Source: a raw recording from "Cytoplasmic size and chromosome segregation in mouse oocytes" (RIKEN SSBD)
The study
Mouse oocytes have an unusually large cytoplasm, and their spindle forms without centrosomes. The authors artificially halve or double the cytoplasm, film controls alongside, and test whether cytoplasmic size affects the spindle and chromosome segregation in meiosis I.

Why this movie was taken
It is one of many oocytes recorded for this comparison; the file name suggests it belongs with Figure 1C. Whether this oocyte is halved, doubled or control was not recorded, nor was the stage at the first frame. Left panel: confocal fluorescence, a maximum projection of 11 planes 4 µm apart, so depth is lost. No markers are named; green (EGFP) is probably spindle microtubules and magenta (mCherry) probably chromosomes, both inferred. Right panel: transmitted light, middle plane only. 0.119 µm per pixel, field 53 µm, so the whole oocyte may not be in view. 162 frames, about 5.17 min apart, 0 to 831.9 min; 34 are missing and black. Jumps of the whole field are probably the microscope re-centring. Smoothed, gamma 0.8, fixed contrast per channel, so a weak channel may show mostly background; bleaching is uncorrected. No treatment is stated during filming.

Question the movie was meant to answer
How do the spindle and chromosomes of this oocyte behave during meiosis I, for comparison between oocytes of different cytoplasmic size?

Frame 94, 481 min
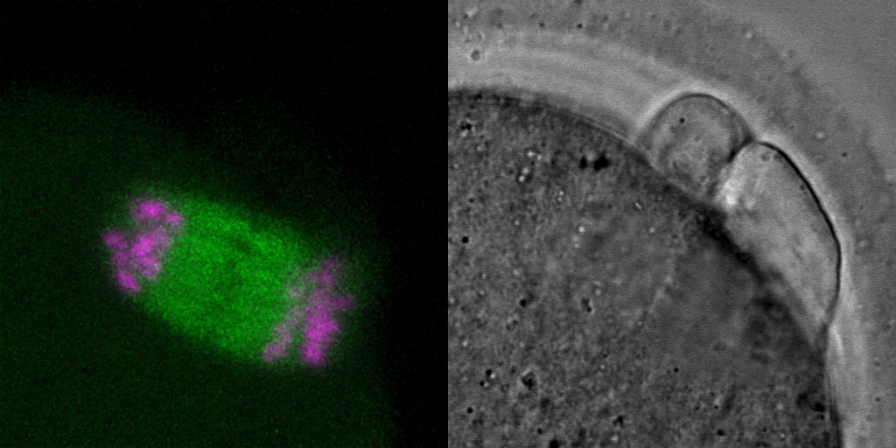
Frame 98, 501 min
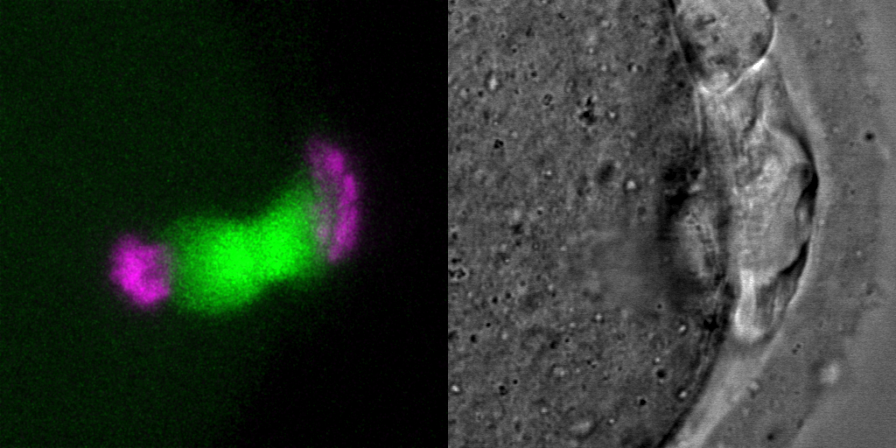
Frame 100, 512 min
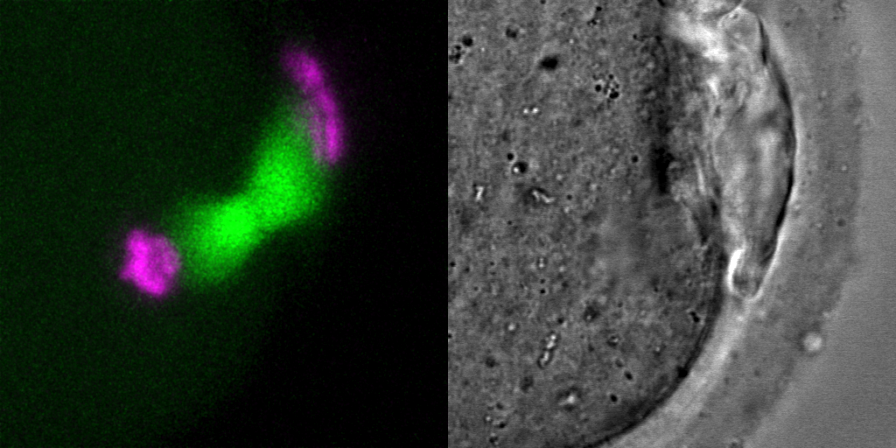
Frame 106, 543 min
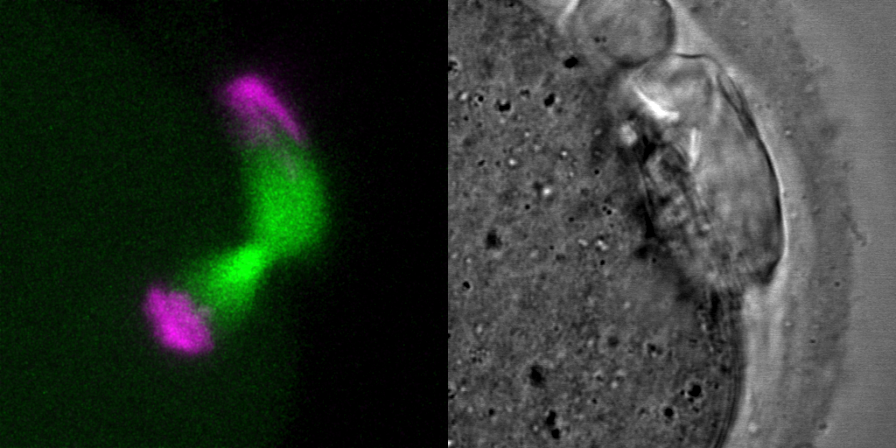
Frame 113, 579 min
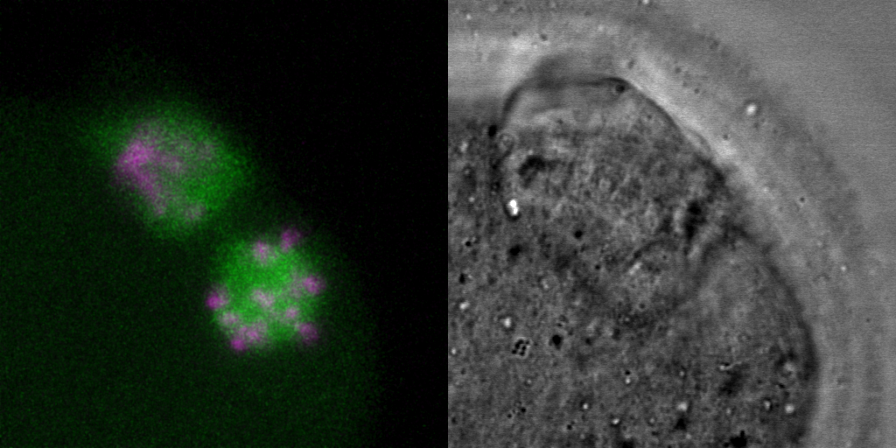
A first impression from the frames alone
The losing cortical bulge seems to persist as a chromosome-free body instead of being reabsorbed. Seen: the smaller bulge is nearly spherical by 481 min, sits beside the polar body at 496-501 min, and a similar clear round body remains at 615-651 min without chromosome signal. The description available for anaphase II has this protrusion collapse. Inference: the furrow or its own neck may have pinched it off as an anucleate cytoplast, so the egg loses extra cytoplasm. Its identity across the gaps is inferred, and it could be a later polar body fragment.

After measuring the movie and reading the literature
Chromosome-free ball persists beside the polar body
When this mouse egg divided, its surface bulged in two places; one bulge became the polar body, and a chromosome-free ball about a hundredth of a millimetre wide, possibly what was left of the other, was still under the egg coat more than five hours later.

Tests that are missing come first. Whether the ball is cut off needs a membrane marker in 3D or an exchange test; neither can be run on these files. A random-position control for the size fit did not complete. Pinching off is therefore shown in none of the 2 side-on divisions.

What is seen: a mouse egg normally discards half its chromosomes in one small polar body. Here the first division starts with the spindle almost along the surface. At 475 min (frame 93) two bulges stand by the separating chromosome sets with a cleft between. One interval later the polar body is a flattened lens, and beside the cleft is a clean sphere about 11 um wide. The spindle turns, one chromosome set goes into the lens and the other into the egg; the sphere shows neither.

The first reader's worry was identity across gaps. The sphere is present at 94-99, partly at 105-109, then in the available frames from 112 to 127, sometimes out of focus, and a matching one at 157-158, about 811 min. Fitted diameters stay at 9.5-12.9 um, red inside is close to background, and green is dim but present. Projection cannot have made it, since it is seen in the single transmitted-light plane, but that plane can hide a neck.

What it is remains open. The simplest account is that the losing bulge mostly emptied and its remainder rounded up. The change fell within one interval and the sphere lies by the furrow, so it could instead be a lobe of the polar body.

L5, the only other side-on division, also shows two bulges and then a chromosome-free round body, at the end away from the polar chromosomes. Its fitted size falls from 11.4 to about 8 um over five frames as it leaves focus and field, which does not support constant size; a similar body seen later is only inferred to be the same. L48 and L3 divide end-on and cannot decide; L3's small bleb looks attached to the polar body. Which oocytes were halved or doubled is not recorded.

The nearest paper opened, PMC8448345, describes the same geometry in meiosis II, where the losing protrusion collapses. Anucleate fragments are known in human embryos (PMC8836137). Left as new is a chromosome-free ball remaining after a two-bulge meiosis I, seen in one oocyte over hours and in a second for at least a short time. My search covered open papers only and the source paper could not be read. I rate this a real body of uncertain identity.

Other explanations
Probabilities are exclusive. 1) Stalked bleb still joined to the egg, 25%. For: base always in contact, no exchange test. Against: the losing protrusion in meiosis II collapses within tens of minutes. 2) Lobe or fragment of the polar body, 25%. For: always touching or near it; L3's small bleb looks attached to a polar body; at frame 94 the sphere is beside the cleft and could belong to either side. Against: in L5 it is at the end away from the polar chromosomes. The first reader's version, a late fragment, is unlikely because the sphere is there from frame 94. 3) Frame-94 and late spheres are different objects, about 8%. For: it is out of field or only partly visible at frames 100-104 and 131-157, with field recentring. Against: same size, look and neighbour. 4) Optical effect or loose debris, about 4%. Against: absent in 88-91 and 93, appears at the division site, carries green label.

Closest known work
Nearest: PMC8448345 (passages opened): meiosis II, two protrusions over two chromatid sets, furrow between, spindle rotation; one becomes the polar body, the other collapses. Same geometry; left as new here: it is meiosis I, and a chromosome-free ball remains. PMC3179692 (passages opened): cap protrusion plus one-sided furrow rotate the meiosis II spindle; no persistent losing bulge in the passages read. PMC6168559 (passages opened): meiosis I protrusion follows anaphase onset; mentions two empty protrusions in meiosis II and the dispute over parallel spindles in meiosis I. PMC7341875 (passages opened): meiosis I polar body protrusion or bulge; no extra anucleate body in the passages read. PMC8836137 (passages opened): anucleate perivitelline fragments in human embryos; same kind of object, other species and stage.

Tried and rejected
Late fragmentation of the polar body: rejected as the main reading, since a sphere is present at frame 94. Shrinkage: none in the main movie, but L5 fits fall from 11.4 to about 8 um over frames 100-105. Green relative to ooplasm as a test of lost continuity: uninformative; it is already dim at frame 94 and shows no clear trend. Not obtained: random-position null for the fit and L48 sizes (script stopped). Cannot be run on these files: neck tracking, exchange test, 3D outline. Projection: it cannot create the sphere, which is seen in a single transmitted-light plane, and a maximum projection could only add chromosome signal, not hide it within the imaged depth; chromosomes outside the 11 planes would be missed. The single plane can hide a neck, and recentring and missing frames cause the identity gaps.

